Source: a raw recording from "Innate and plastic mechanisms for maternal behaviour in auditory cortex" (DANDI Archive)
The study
The authors image calcium in excitatory or inhibitory neurons of the auditory cortex of female mice while playing pure tones, recorded pup distress calls, or calls morphed in tempo. They ask how much of the cortex's sensitivity to pup calls is innate, and how experience with pups and oxytocin shape it.

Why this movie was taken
It is one of many recordings, made to compare cortical responses before and after virgin females start retrieving pups. This C57BL/6 virgin was co-housed with a mother and litter, tested for retrieval every 12 hours, and imaged here 24 h after her first retrieval. Prototypical pup calls (those with the most common interval between syllables; files 71b, j6a, 61f) were played, but sound times are not stored. In vivo two-photon imaging, one grey panel: a calcium indicator (type not recorded) in excitatory neurons brightens as calcium rises with firing. The clip is an excerpt (raw frames 422-655 of 1220), 0 to 59.14 s, about 0.26 s per frame. Each frame is a running mean of 3 (0.8 s), lightly smoothed, so brief events are blurred. Contrast is fixed, gamma 0.7. No motion or bleaching correction; scale not recorded; the picture may be rotated or mirrored. The clip was not chosen for its content and may be uneventful.

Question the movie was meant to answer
Do excitatory neurons in the auditory cortex change in brightness while prototypical pup calls are played, and if so which cells, when and for how long?

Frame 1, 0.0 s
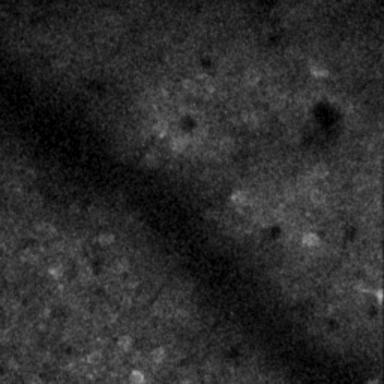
This is living auditory cortex, probably its upper layers, where excitatory neurons carry a calcium indicator. When such a neuron fires, calcium enters through voltage-gated channels, the indicator brightens within a fraction of a second, and the signal fades over one to a few seconds, depending on the indicator, as calcium is pumped out or buffered. Sound reaches these cells through thalamic and local cortical inputs, while inhibitory neurons, not labelled here, limit how many fire. In other co-housed virgins, auditory cortex responses to pup calls grew up to the day of first retrieval and were lower again 24 h later, possibly as inhibition refined them (PMC8387235). Here the test is whether prototypical calls recruit neurons at that same 24 h point.

The population looks mostly quiet, with only a few somata and one process at the field edge standing out from the diffuse neuropil, the mesh of labelled dendrites and axons. Some somata are faint rings, as expected if the indicator is kept out of the nucleus. One frame cannot separate firing from high resting calcium or strong expression, so these cells are a baseline. The broad dark band dividing the field is probably the shadow of a large surface vessel, and the smaller dark holes are probably penetrating vessels or unlabelled cell bodies; activity beneath the band would be hidden.

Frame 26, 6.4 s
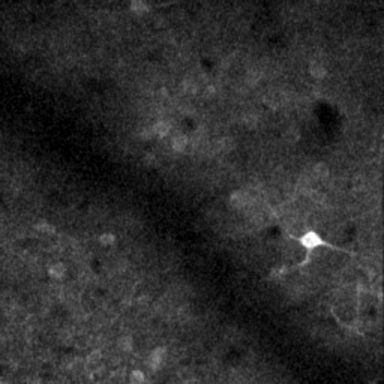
Excitatory neurons are firing one or two at a time, not as a group. A cell across the vessel shadow brightens with its dendrites by 2.0 s and sinks back over the next 2 to 3 s. A soma at the opposite field edge starts to rise with it, peaks near 3.5 s with a faint process, and rises again at 6.1 to 6.7 s. A third cell, deeper across the shadow, lights soma and branches near 3.1 s; its branches have nearly gone about a second later, but the soma still holds roughly half its rise near 4.4 s. The strongest event is at 6.4 s: a neuron that had stayed steady flares within about a second, and its dendrites appear with it. Its earlier glow was therefore a low baseline, not strong firing.

This probably reflects a burst of spikes, with backpropagating action potentials opening calcium channels along the dendrites. The separate curved processes nearby could be its own branches re-entering the plane or another cell's.

Most other somata and the neuropil barely change, so firing is sparse, as is typical of upper auditory cortex. Without sound times, these events could be call responses or spontaneous firing.

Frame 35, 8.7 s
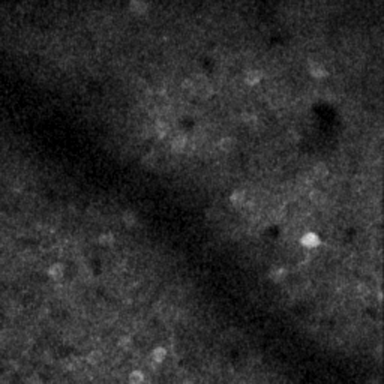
The neuron that flared is now clearing its calcium, with the branches emptying before the cell body. Its soma stays near maximum through 6.7 s and then declines, still well above its earlier baseline at 8.7 s. The thin dendrites dim sooner, and the curved processes nearby are almost gone by 7.2 s. Thin branches have more membrane per volume, so pumps can clear them faster, while the larger soma probably holds calcium and bound indicator longer. A small focus shift may contribute: the lower branch and the small body at its end sharpen at 7.7 to 8.2 s while the soma fades, so that is not clear evidence of new firing.

A second neuron, on the same side of the vessel shadow but far from the first, brightens from about 7.2 s, is strongest near 7.7 to 8.2 s, and is dimmer by 8.7 s. Across the shadow, a soma adjoining the cell that lit its branches at 3.1 s rises modestly and peaks near 8.4 s. These probably reflect weaker, separate bursts, although the same focus shift could add to them. The neuropil shows no matching surge, so there is still no sign of a shared population response.

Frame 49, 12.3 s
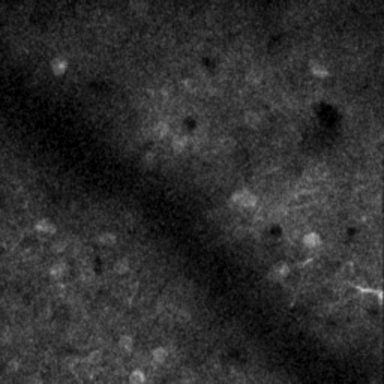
After a lull of about two seconds, several excitatory neurons become active close together, the first hint here of shared recruitment. One neuron near the large dark hole brightens alone at about 11.0 s and weakens by 11.8 s. A cell across the vessel shadow then begins to rise at 11.8 s. By 12.3 s it is joined by a previously invisible neuron at the far end of the shadow, a broadened soma or pair of somata beside the shadow, and a bright dendrite at the field edge, probably from a cell just outside the plane. The neuropil around the soma pair and this dendrite brightens by about a tenth, but not elsewhere.

Common input, perhaps sound-driven or a spontaneous network event, could recruit such scattered cells. Finer processes and vessel edges also sharpen, so a focus shift probably contributes, but it poorly explains the strong dendrite. Many labelled somata barely change.

The earlier flared neuron dims until about 11 s, then levels off slightly above its old baseline; residual spiking or slow indicator kinetics could explain this. The branch below it returns without its soma brightening, so that is not clear new firing.

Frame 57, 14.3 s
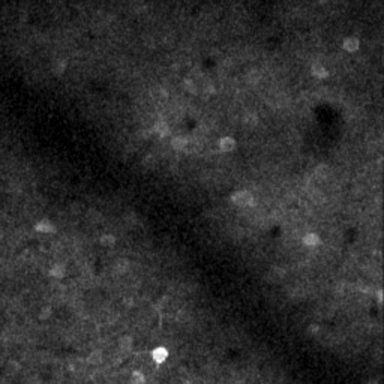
Firing passes from one set of excitatory neurons to another rather than building into a shared population response. The group active at 12.3 s is clearing its calcium: the neuron at the far end of the vessel shadow nearly disappears by 14.3 s, the broadened soma dims after about 13.1 s, and the edge dendrite fades.

Meanwhile a neuron across the shadow, faint at 12.3 s, brightens from 12.5 s and is strong by 13.1 s. It dips slightly around 13.6 s, then reaches its highest level so far at 14.3 s. Its thin dendrite appears, fades and reappears in step, so the cell probably fired two bursts, the second adding calcium before the first had cleared.

Two ring-shaped somata join on the other side, one from 13.1 s and another near the field edge from 14.1 s. Such staggered onsets fit independent firing or differing response delays, so they cannot be tied to a call. The fine processes fade along with a nearby soma, consistent with the suspected focus shift reversing.

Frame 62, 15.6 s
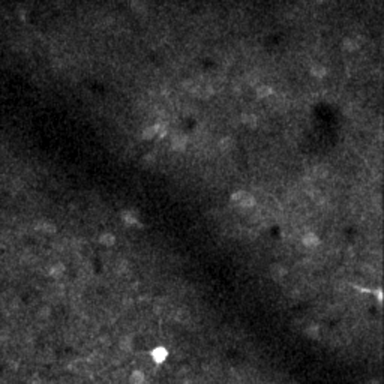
The strongly active excitatory neuron across the vessel shadow is still firing or holding a large calcium load. Its soma brightens further and stays at the display limit, while long side dendrites and a forked branch beyond the soma stand out by 14.6 to 14.8 s. The forked branch then fades by 15.6 s, so the thinner branches are probably clearing calcium after the burst; the clipped soma cannot show whether spiking continues.

The corner ring-shaped soma peaks near 14.8 s together with a small soma between the vessel-hole neuron and the shadow, and both fade by 15.6 s. The edge dendrite lights again from 14.8 s and is strong by 15.1 s. This second rise favours genuine activity, probably in a cell just outside the view.

Other cells begin to brighten within about half a second, from 15.0 to 15.5 s: a soma beside the shadow, a small cluster across it, a soma near the large hole and a small body in another corner. The neuropil rises by about 5% over much of the field. Recruitment is still weak and involves few somata, but with 0.8 s averaging these onsets cannot be told apart, so shared input, perhaps a call or a spontaneous network event, is possible here.

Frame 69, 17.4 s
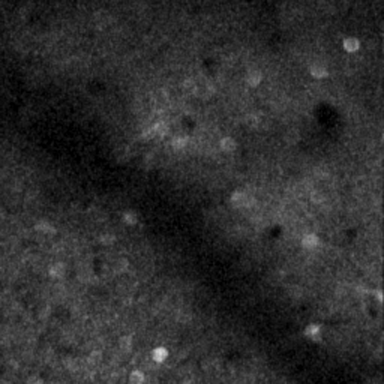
The strongly active neuron across the vessel shadow has stopped its main burst and is clearing calcium. Its soma stays at the display limit until about 16.4 s, then drops clearly by 16.9 s and further by 17.4 s, while its dendrites disappear. The edge dendrite dims over the same period, as expected if its parent cell has also quietened.

Firing meanwhile moves to other neurons in loose pairs. Two somata on the vessel-hole side rise at 16.1 to 16.4 s, one as a clear ring, and both are weakening by 17.4 s. From 17.2 s, the corner ring-shaped soma and the small soma between the vessel-hole neuron and the shadow brighten together, as they did near 14.8 s. The small soma lies at the opposite end of the shadow from the cell active at 12.3 s, so it is a different neuron. The repeat makes shared input to this distant pair more plausible, although chance remains possible and the 0.8 s averaging hides their exact order. A slight focus shift, which blurs the soma pair beside the shadow, probably affects the weaker changes. The neuropil settles back after its small rise near 15.4 s.

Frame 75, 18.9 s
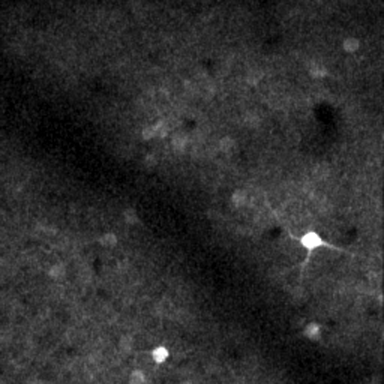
Two excitatory neurons on opposite sides of the vessel shadow now burst at nearly the same time. One, probably the cell that flared at 6.4 s given its lower branch, begins to brighten around 18.2 s, has a bright-rimmed soma by 18.4 s and reaches the display limit by 18.9 s, with at least three dendrites standing out. Calcium is therefore entering throughout the visible cell, probably as a rapid spike train invades the dendrites.

The other is the cell that had been clearing its calcium: it dims until about 17.9 s, turns upward at 18.2 s and is back at the limit by about 18.4 s, with thin branches reappearing. Its quiet spell was thus only a pause.

Shared excitation, including from a call, could link the two, but both have burst without the other before, so chance remains possible. The corner soma dims after 18.4 s, the edge dendrite fades, and the neuropil shows no surge, arguing against broad recruitment.

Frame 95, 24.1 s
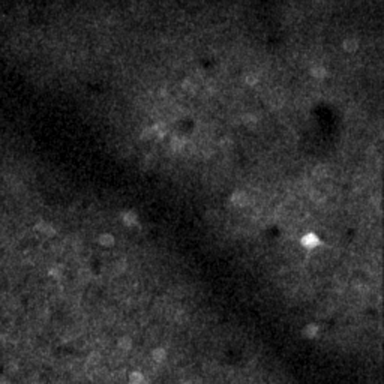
The two strong bursts have ended and both neurons are clearing calcium, at different rates. The cell across the vessel shadow is already dimmer by 19.7 s and close to its resting level by 24.1 s. Its partner stays at the display limit until about 22.3 s and is still bright at 24.1 s. Its side dendrite and soma dim slightly until about 20.0 s and brighten again by 20.7 s, so a second burst probably topped up its calcium; the dendrite then shortens by 21.5 s, so most firing had probably stopped by then.

Weaker activity continues elsewhere. Near the large vessel hole, one soma brightens by 19.7 s and fades by 20.7 s, while a neighbour holds until about 20.7 s before dimming.

The corner soma, nearly invisible at 20.7 to 21.5 s, returns at 22.3 s, as the small soma between the vessel-hole neuron and the shadow brightens too. This is the third time the two have risen together, after 14.8 and 17.2 s, which makes shared input or a connection between them more likely than chance alone. A common focus shift is a weaker explanation, because their neighbours do not change with them. The neuropil still shows no surge.

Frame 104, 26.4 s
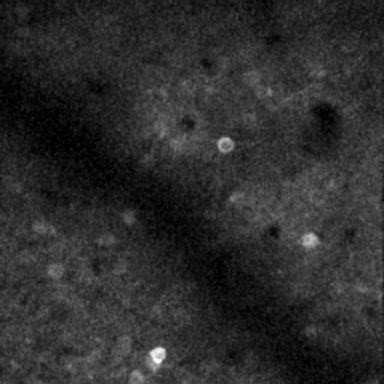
A new strong burst now dominates: a neuron across the vessel shadow, the one that lit its branches at 3.1 s, starts at 24.6 s, and by 24.8 to 25.1 s the same long branches stand out, some reaching toward the shadow. Spikes are probably invading its dendrites and opening calcium channels there. The branches fade by 25.6 s and are nearly gone by 26.1 s. An adjoining soma then brightens, becoming a rimmed body by 26.1 to 26.4 s while the first stays bright. It sits where the strong cell of 13 to 19 s sat and rises over a second later than its neighbour, so two neighbouring neurons probably fired in turn, perhaps because one excites the other or both receive common input.

Two somata elsewhere on that side brighten modestly at 24.6 to 24.8 s, possibly sharing input. At 26.4 s a ring-shaped neuron across the shadow flares abruptly, about half a second after the adjoining soma begins to rise, so firing remains staggered.

The long-lasting bright neuron dims steadily, clearing calcium without a visible restart. The corner soma and the small soma that rose with it at 22.3 s fade too.

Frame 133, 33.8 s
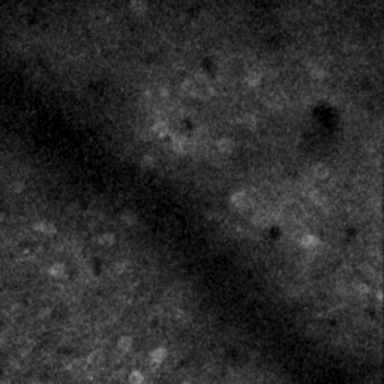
Several excitatory neurons brighten together near 28.2 s, after which this part of the cortex falls into its quietest spell since the early lull. The ring-shaped neuron that flared at 26.4 s peaks at 26.9 s, dips until about 27.9 s and rises again to 28.9 s, so it probably fired a second burst. Its dark centre fills in meanwhile, perhaps as calcium spreads into a nucleus containing some indicator, or because focus moved toward the top of the cell.

In the same half-second, from 28.0 to 28.4 s, a second soma on that side, the edge dendrite and two somata cut by opposite field edges also brighten. This near-common onset in separate parts of the field makes shared input plausible, from a call or from within the network, although the neuropil rises only slightly. The second soma is much weaker by 30.2 s and the dendrite gone by 31.2 s, while the ring neuron fades more slowly, almost to its surroundings by 33.8 s.

The two adjoining cells across the vessel shadow also hold calcium until about 28.4 s and then decay over several seconds, and the long-lasting bright neuron keeps dimming. Recruitment stays limited to a few cells and cannot be tied to a call.

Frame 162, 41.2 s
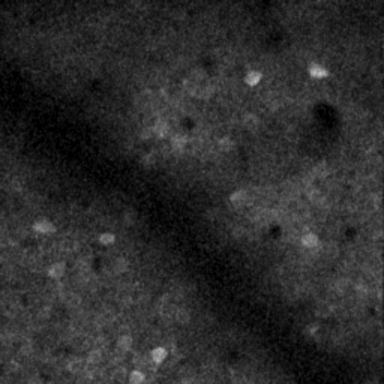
The quiet spell ends as several excitatory neurons fire in sequence, some of them twice. The strong cell deep across the shadow brightens from 34.1 s, and by 35.1 s a neuron on the vessel-hole side shows a bright rim and short processes too. Both are dimmer at 36.4 s, so calcium is clearing. The deep soma rises again by 37.1 s without its partner, which flares again at 39.9 s without the deep soma; their first coincidence therefore does not make them a reliable pair.

Other cells hold calcium longer. A ring-shaped soma and a soma beside the large hole start together at 36.4 to 36.6 s. The ring peaks near 36.9 s, stays almost level until about 39 s and has nearly faded by 41.2 s. The soma beside the hole dips after 37.1 s, rises higher at 39.2 to 39.4 s and is still bright at 41.2 s, so it probably fired again. Across the shadow, one neuron brightens near 36.1 s and again near 38 s, and another at 39.4 to 39.9 s.

The repeat flare, about 5 s apart, could reflect recurring calls or spontaneous bursts. Mostly staggered onsets and steady neuropil still argue against broad recruitment.

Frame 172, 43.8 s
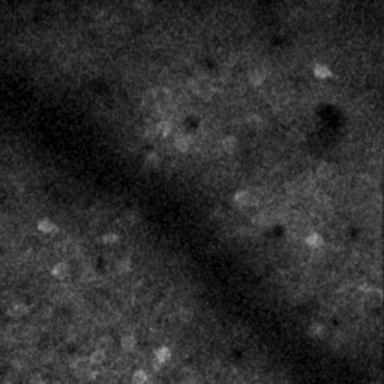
Calcium is clearing from most of the recently active neurons, while one cell, probably just outside the view, fires briefly. The edge dendrite, absent at 42.0 s, is bright by 42.5 s, weakens by 43.3 s and is nearly gone at 43.8 s. This quick rise and roughly one-second fall fit a brief spike burst whose calcium is soon pumped out of a thin branch. The strong cell across the shadow brightens modestly from 42.8 s, peaks near 43.3 s and weakens again, perhaps a few extra spikes. The cells active with the dendrite at 28.4 s mostly stay quiet, so that earlier overlap need not reflect a fixed group.

The soma beside the large hole finally dims, and its neighbour sinks gradually to a faint outline by 43.8 s, suggesting both have stopped strong firing. Across the shadow, another soma also fades. The tissue shifts slightly sideways from about 43.3 s, so the small recovery of the soma beside the hole may not be firing. The neuropil stays steady, with no sign of a shared call response.

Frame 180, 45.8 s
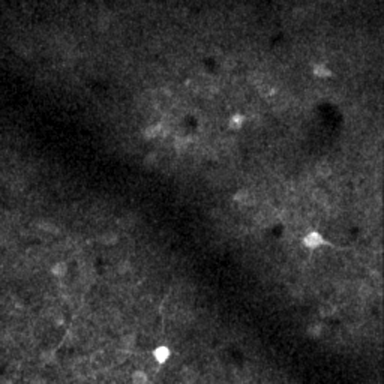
A wider recruitment begins, with excitatory neurons on both sides of the vessel shadow bursting almost together. Two are steady through 45.1 s; by 45.6 s the cell across the shadow has a very bright soma and a long branch, while its partner is bright with a short lower process. By 45.8 s the first is at the display limit and the second also shows a side dendrite, so calcium is probably entering soma and branches during rapid spiking. A third, smaller soma on the vessel-hole side starts at the same moment and, relative to its own faint baseline, rises more than either.

The lower branch suggests the partner is the cell from 6.4 and 18.9 s, perhaps making this a repeat of the 18.9 s pairing. Averaging hides sub-second order.

The neuropil now brightens too, by about 8% over most of the field at 45.8 s, so axons and dendrites of many unseen cells are probably active. Shared input, possibly a call, is more plausible than before. However, the brain has been displaced sideways since 43.5 s, by less than a fifth of a soma width. Spontaneous twitches are accompanied by activity in some excitatory auditory cortex neurons in other mice (PMC13326863), so movement or arousal is an alternative, and a small focus change may add to it. Most somata do not burst.

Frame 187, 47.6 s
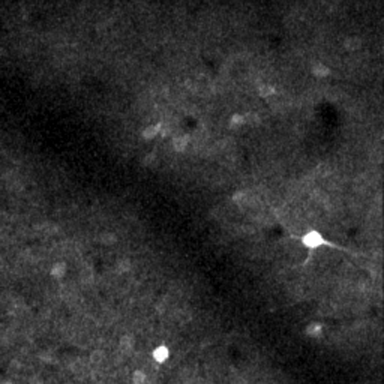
The recruitment peaks and then breaks up into individual bursts. At 46.1 to 46.3 s the neuropil is about 10% brighter over most of the field, the strongest such rise so far; since neuropil pools axons and dendrites of many cells (PMC5519560), activity is probably widespread at this moment. A ring-shaped soma near the large hole, a cluster beside the smaller dark hole and a small body in a far corner brighten within the same second, and a thin process shows across the shadow. The rise is over by about 47 s. It could be call-driven, but the brain was still displaced, so movement or arousal could also cause it.

The neuron on the vessel-hole side then fires a second, stronger burst. It clears some calcium until 46.6 s, turns upward by 47.1 s and is at the display limit by 47.4 to 47.6 s, with three dendrites now visible. Calcium is probably entering the branches as a denser spike train invades them. The small soma below it brightens with this burst, perhaps through shared input. The partner across the shadow loses its long branch by about 46.6 s, and its soma dips until about 47.4 s before turning up again at 47.6 s, so it probably restarts just behind.

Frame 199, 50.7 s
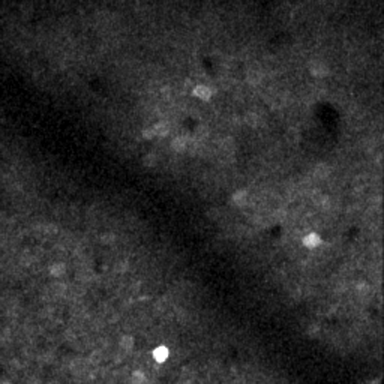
The neuron on the vessel-hole side has ended its double burst and is clearing calcium, while its partner across the shadow finishes its own second burst, about half a second behind. In the first cell, two of the three dendrites fade by about 48.6 s; the longer side dendrite shortens more slowly, and the soma leaves the display limit around 49.2 s but is still bright at 50.7 s. The small soma below it fades over the same period.

The partner's thin branch reappears at 48.1 s, is fainter at 48.6 s and then disappears. Its soma stays at the display limit, hiding whether it is still spiking or only slow to clear.

At 50.7 s a ring-shaped neuron near the smaller dark holes lights up alone, not visible half a second earlier. The neuropil shows only a small rise near 49.4 s, so firing is sparse again and cannot be tied to a call.

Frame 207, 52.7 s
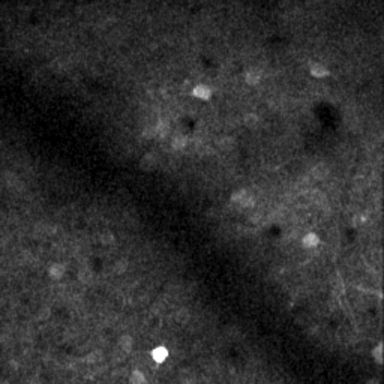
Several excitatory neurons brighten together on the vessel-hole side, but a focus shift probably explains part of this. By 52.7 s the broadened soma pair beside the shadow rises a little, and a soma cut by the field edge brightens strongly from 52.5 s. This soma lies at the opposite end of the shadow from the cell active at 12.3 s, which barely changes, so only part of the 12.3 s group returns. The edge dendrite is at most faint. Long thin processes appear nearby, and the neuropil on this side alone is about a tenth brighter, as it was at 12.3 s. The branch below the vessel-hole neuron reappears near 52.0 to 52.2 s while that soma keeps dimming. A patch that returns with fine processes could lie in a slightly different plane, or reflect local input to these cells.

Firing looks more convincing in three somata. The edge soma roughly doubles its brightness within half a second. The ring-shaped neuron that lit up at 50.7 s fades by 51.7 to 52.0 s, then brightens again at 52.5 s with its centre filled, probably a second burst plus some focus change. A soma near the large hole climbs from 52.0 s. The strong cell across the shadow stays at the display limit.

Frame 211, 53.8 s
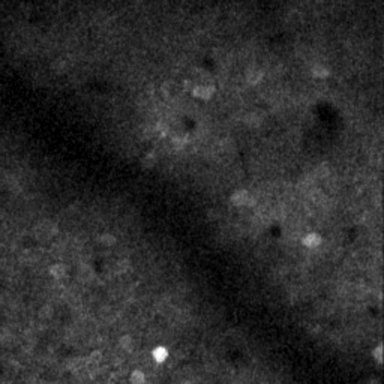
The excitatory neurons are mostly clearing calcium, and no new burst appears. The ring-shaped neuron that brightened again at 52.5 s is dimmer by 53.3 s and much weaker by 53.8 s, as expected if its second burst was short. The soma near the large hole fades over the same second, so its rise was also brief. The strong cell across the shadow begins to dim around its edges by 53.5 to 53.8 s, probably because spiking has slowed enough for removal to outpace calcium entry.

The long fine processes near the field edge blur and vanish between 53.3 and 53.5 s, and the raised neuropil around them settles back. That fits a focus shift reversing, although local activity ending would look similar. The soma cut by the field edge reaches its maximum near 53.3 s and then declines only slowly, still far above its starting level at 53.8 s. This slow fall fits calcium clearing from a cell body after a real burst. The soma pair dims to near its starting level. No broad neuropil surge follows.

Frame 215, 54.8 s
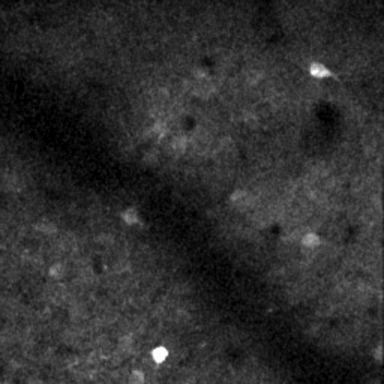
Three excitatory neurons on both sides of the vessel shadow become active within about half a second. The strong cell across the shadow probably restarts first: its soma brightens from 54.0 s and a thin branch stands out at 54.0 to 54.5 s, fading by 54.8 s. The dimming at 53.8 s was therefore only a brief pause, not the end of its activity.

A soma at the shadow's edge on the same side emerges from 54.3 s, then a neuron beside the large vessel hole flares sharply by 54.5 s and is brighter at 54.8 s. Its tapering process lights up with the soma, as expected if spikes drive calcium into both. Shared input, possibly a call, could link the three, but averaging blurs their order.

The ring-shaped neuron, the soma pair and the soma cut by the field edge fade meanwhile. Calcium clearance and a slight focus shift probably both contribute; focus alone poorly explains the sharp flare. The neuropil rises only slightly.

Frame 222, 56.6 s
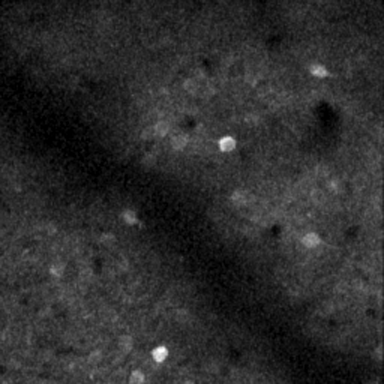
A ring-shaped excitatory neuron, at the position of the one that flared at 26.4 s, fires while the three cells active at 54.8 s mostly quieten. Faint or absent at 55.3 s, it has a bright rim by 55.8 s, peaks around 56.1 to 56.3 s and is only slightly dimmer at 56.6 s. Its dimmer centre fits an indicator mostly kept out of the nucleus. A thin process below it and a long straight one running past the large vessel hole appear with the soma and fade by 56.6 s. Both also appeared with its burst at 26.6 to 26.9 s, so the long one is probably its dendrite, invaded by spikes and then cleared quickly.

The neuron beside the large hole peaks near 55.0 s and then declines steadily, so its burst was short. The strong cell across the shadow leaves the display limit by about 56.3 s, while the shadow-edge soma fades only slightly.

The vessel-hole neuron's side dendrite sharpens at 56.6 s as its soma begins a small rise, so a few spikes are likely. The new cell starts over a second after the earlier flare, and the neuropil rises only slightly, which again fits sequential firing better than one shared call response.

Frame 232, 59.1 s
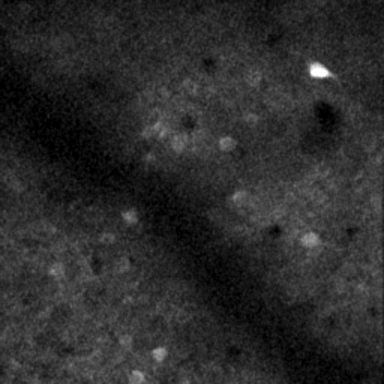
The neuron beside the large vessel hole bursts again, more strongly than at 54.8 s. Its calcium falls until about 57.3 s, then its soma jumps to the display limit between 57.9 and 58.4 s and stays there through 59.1 s. The tapering process brightens with it, so a denser spike train is probably driving calcium into both; clipping hides whether firing continues. Focus alone poorly explains so large a rise in one cell.

One of its two partners at 54.8 s, the shadow-edge soma, rises again modestly and peaks near 58.1 s, so this pair may share input. The other, the strong cell across the shadow, mostly dims. The vessel-hole neuron shows a small rise from 56.6 to 57.9 s with short dendrites. The ring-shaped neuron pauses in its decline near 57.6 to 57.9 s, perhaps with a few more spikes, then fades to a faint disc by 59.1 s.

Over this minute, individual excitatory neurons clearly brighten for about one to several seconds, some repeatedly. Most of this is sparse and staggered, with one brief neuropil rise across the field at about 46 s. Without sound times, the firing could be call-evoked or spontaneous.

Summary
Excitatory neurons report firing here through calcium: spikes open calcium channels, the indicator brightens, and the signal falls as calcium is removed. Over this minute activity stayed mostly sparse, with individual cells bursting at different times. A neuron on the vessel-hole side, probably the same one each time, flared at 6.4 s, 18.9 s, and in a double burst at 45.8 and 47.6 s. A strong cell across the vessel shadow was active from about 13 to 16 s, restarted at 18.2 s, fired again at 26 to 28 s and from 34 s, and after 45.6 s stayed at or near the display limit for most of the time until about 56 s. An adjoining neuron burst with long branches at 3.1 s and again at 24.6 s. Quiet spells fell around 9 to 11 s and 31 to 34 s. A neuron beside the large hole burst at 54.8 s and more strongly at 58.4 s.

The clearest exception to sparse firing came at 45.3 to 46.6 s, when several cells on both sides of the shadow rose within about a second and the neuropil brightened by about 10% over most of the field. Smaller clusters of onsets fell near 15 s and 28 s. Near 12.3 and 52.7 s one side of the field brightened with fine processes, where a focus shift probably contributes.

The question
The movie answers this partly. Some excitatory neurons clearly change in brightness during the recording: the strong cell across the shadow (15.6 and 50.7 s), the vessel-hole neuron (6.4, 18.9 and 47.6 s), one ring-shaped cell (26.4 and 56.1 s) and another (50.7 s), and the cell beside the large hole (59.1 s). Many events last about one to three seconds, while some cells stay bright for five to ten. Most visible somata change little. Onsets are mostly staggered, and clusters of the size seen are also expected by chance among cells this active; the field-wide neuropil rise at 46 s is the best sign of shared input.

Whether calls cause any of this is not answered. Sound times are missing, the 0.8 s averaging blurs latency, and this recording has no marked silent period. Brief neuropil rises of about 7 to 10% also occur in the same mouse during another pup-call recording and during pure tones before retrieval, so they are not specific to these calls. The brain was also displaced slightly from 43.3 to 49.4 s, so movement or arousal could explain the 46 s event.

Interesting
1. One cell across the shadow stayed bright for about ten seconds (45.6 to 56 s), with branches reappearing at 48.1 and 54.0 s. This could mean repeated bursting, slow clearance, or unusually high indicator expression. Moderately sure that it re-fired. Test: unclipped traces, with cell-attached recording during imaging.

2. A ring-shaped soma near the field corner and a small soma between the vessel-hole neuron and the shadow rose together three times (about 14.8, 17.2 and 22.3 s), and their brightness follows each other more closely than when one is shifted in time. They may share input. Moderate confidence, because both were active mainly in this part of the movie. The strong cell and the vessel-hole neuron also coincided at 18.2 and 45.6 s, but no more than chance allows. Test: repeat over the full recording, then align to call times.

3. Dendrites brightened with somata and faded sooner (6.4 to 8.7 s; 24.6 to 26.1 s). Backpropagating spikes and faster clearance in thin branches could explain this. Fairly sure of the order, less of the cause, because branches leave focus easily. Test: fast multi-plane imaging with a calcium-insensitive reference label.

4. The neuropil rise at 46 s began about two seconds after the brain shifted sideways. It could follow a call, a movement or a change in arousal; a small focus change may add to it. Fairly sure of the rise, unsure of the cause. Test: record sound and body movement with the imaging.

